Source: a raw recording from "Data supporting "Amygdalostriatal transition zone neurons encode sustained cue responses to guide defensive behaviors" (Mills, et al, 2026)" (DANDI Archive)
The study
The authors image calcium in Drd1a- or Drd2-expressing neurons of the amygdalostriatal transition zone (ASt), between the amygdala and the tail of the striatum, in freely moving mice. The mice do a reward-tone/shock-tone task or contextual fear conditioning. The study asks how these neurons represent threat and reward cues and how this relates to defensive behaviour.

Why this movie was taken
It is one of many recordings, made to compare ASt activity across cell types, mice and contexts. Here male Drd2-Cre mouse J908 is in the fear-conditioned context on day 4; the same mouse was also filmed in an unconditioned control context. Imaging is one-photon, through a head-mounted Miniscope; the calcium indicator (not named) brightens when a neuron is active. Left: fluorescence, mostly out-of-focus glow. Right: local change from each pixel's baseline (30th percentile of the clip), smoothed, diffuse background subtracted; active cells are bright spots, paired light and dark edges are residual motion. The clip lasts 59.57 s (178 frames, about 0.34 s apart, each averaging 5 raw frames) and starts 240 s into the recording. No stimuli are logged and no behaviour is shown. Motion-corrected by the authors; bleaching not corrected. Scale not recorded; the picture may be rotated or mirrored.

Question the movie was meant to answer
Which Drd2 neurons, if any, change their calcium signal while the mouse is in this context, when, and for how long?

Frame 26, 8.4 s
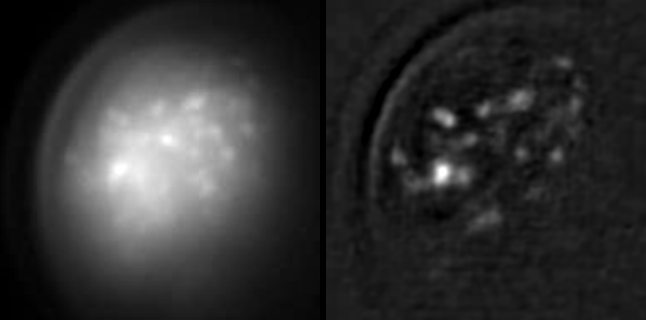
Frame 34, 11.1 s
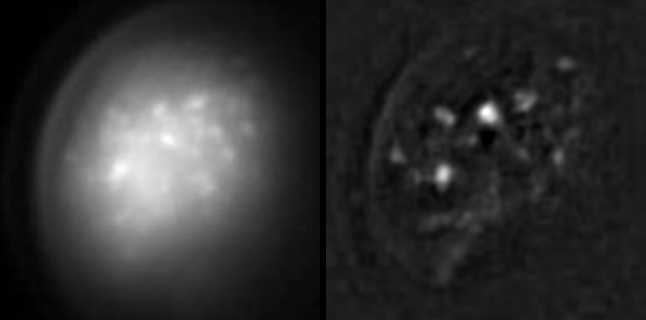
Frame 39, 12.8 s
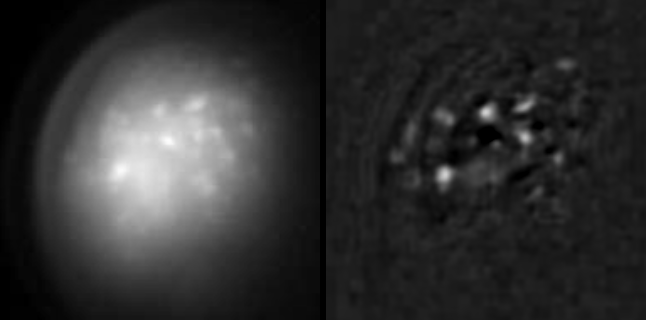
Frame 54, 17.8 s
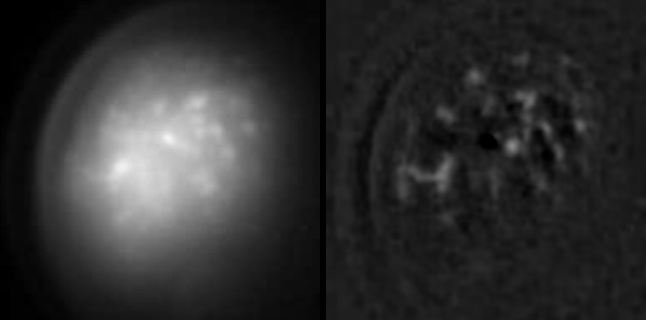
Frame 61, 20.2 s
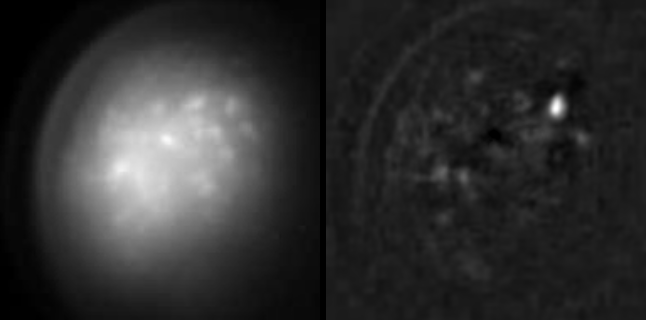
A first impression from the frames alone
A partly repeated sequence: much of the 8-15 s group returns at about 39-46 s. Seen: the margin site, the place of the elongated cell and a border source are all raised around 8.4-13.5 s. The compact neuron then lights up (12.5-13.5 s) and a large diffuse patch appears below the central neuron (15.1 s). At 39-45 s the elongated cell, border source and margin site are raised again, the same compact neuron then fires (45.1-45.8 s), and a faint diffuse glow returns at nearly the same place (45.1 s). The 11.1 s burster is also weakly visible at 44.1 s. The notes treat these as separate events and never mention the border source. The repeat is incomplete: the bright burst cell beside the lower paired site does not rejoin, and the margin event at 53.8 s has other partners. Established: striatal neurons can form co-active ensembles that recur. Inference: this may be a loosely ordered ensemble recalled without a logged cue. Only the order margin site before compact neuron is reasonably clear, and with about 30 active sites chance overlap is possible.

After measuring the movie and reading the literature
Apparent repeat of activity order, probably chance
Five sites in one mouse's amygdalostriatal zone lit up in two stretches of a one-minute clip about half a minute apart, but the order partly changed, a search of shuffled data found repeats about as strong, and the one other recording of that mouse did not repeat the full pattern.

Drd2 neurons in this clip fire sparse calcium transients, with fast rises and decays of seconds. The reader saw sites used at 8-15 s used again at 39-46 s and suggested a recalled ensemble. The tests that would decide this, alignment to video and a search of the whole recording, could not be run.

What is seen: 5 of 5 named sites rise in both windows. Margin rises at 8.1 and 42.1 s, border at 7.4 and 39.4 s, elongated weakly by 7.7 s and strongly at 38.4 s, compact at 12.8 and 44.8 s, the diffuse patch around each compact event. All survive my own shift correction. Border and elongated partly follow image shift (R2 0.33 and 0.49); compact does not (0.05).

The order holds only loosely. Margin precedes compact in 2 of 2, but by 4.7 then 2.7 s; border and elongated swap; the diffuse patch has several other rises. The 11 s burster has no second-episode onset, the central neuron joins only the second, and margin's largest event (53.2 s) lacks the sequel.

Chance is not excluded. The whole-field repeat gives p 0.06, blind event sets 0.09-0.16, and the best five sources 0.09, or 0.057 after motion regression. The last test detects nearly all clean planted groups. Against my reading, these values are borderline, and the five chosen sites alone give p 0.001-0.005; they were picked because they repeat. Strongest repeats in all 3 other-mouse movies mostly exceed the same null, but it also removes synchrony and shared motion.

In the mouse's control-context recording the full motif appears in 0 of 1 movies. Compact fires once without precursors and once 6.0 s after border. Border then compact (5.4, 5.4, 6.0 s) ranks first of 2070 directed pairs, yet shuffles match it 74% of the time.

Averaging five raw frames and three-frame smoothing blur onsets by about a second, so sub-second order is untrustworthy. One-photon projection mixes depths, and the diffuse patch tracks its surround (0.76). Subtracting a clip baseline and diffuse background can shape slow signals. A 60 s excerpt leaves only two instances, and the choice of excerpt could create the apparent repeat.

I judge coincidence likeliest (about 60%, inference); shared movement or state is the main rival (about 22%). Cause and mechanism are untested, and the claim covers one mouse. The source passages report no context effect and no freezing correlation. The nearest opened paper, PMC11057506, reports unreliable recruitment and little assembly coordination. Nothing new is established.

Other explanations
(a) Shared behaviour or state drive, similar moments at ~8 and ~39 s recruiting overlapping cells: about 22%. For: similar image offset and raised mean fluorescence in both episodes; other mice show repeats above null. Against: overlap here not above chance after search. Behaviour untested.
(b) Loosely ordered ensemble recall: about 10%. For: 5 of 5 sites in both windows, post hoc p 0.001-0.005. Against: order partly changes, burster and lower paired burst cell do not rejoin, 0 of 1 full repeat.
(c) Motion or focus leakage as the main cause: about 8%. For: elongated R2 0.49, border 0.33; rim arcs in the same frames. Against: both spots stay compact after correction, and the best-five lag is unchanged by motion regression (32.3 s).
(d) Display, splice or saturation: unlikely. No duplicate frames (minimum mean difference 1.27 grey levels), left-panel saturation 0.02%, events recovered from the left panel.

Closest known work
Nearest opened: PMC11057506 (passages): microendoscopy of sparse striatal neurons in freely moving mice; neurons join repeated events unreliably and there is little evidence for coordinated assemblies. Same: partial, unreliable re-use. Differs: region, GCaMP6f, mixed cell types, logged behaviour. Left as new: nothing established; only an untested border-to-compact delay.
PMC13592531 (source, passages opened): same data and region; context means and freezing, no sequence analysis in the passages read.
PMC9893717 (passages opened): recurrent temporal sequences between striatal ensembles. Differs: NMDA-activated striatal tissue ex vivo, with ensemble significance tests.
PMC3240332 and PMC11188713 (not opened, search abstracts only): striatal cell assemblies firing or alternating in sequence.

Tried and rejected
Repeat statistic at two smoothings. Blind event sets with planted motifs. Best-3 and best-5 test, raw and motion-regressed, with planted motifs. Reader's window only (p 0.02-0.03) and five named sites only (p 0.001-0.005): rejected as post hoc. Pairs in both recordings: border-compact p 0.013, elongated-compact 0.063, compact leading margin by 7.7 s 0.034 (the reverse of the proposed order), compact-diffuse 0.26. Among all 1035 pairs, 28 had p <0.01 against 10.3 expected, so some coupling exists in the field; most of the strongest pairs are at near-zero lag. Diffuse patch correlates 0.76 with its surround, so likely out-of-focus light or neuropil. One script failed on an argument and was rewritten.

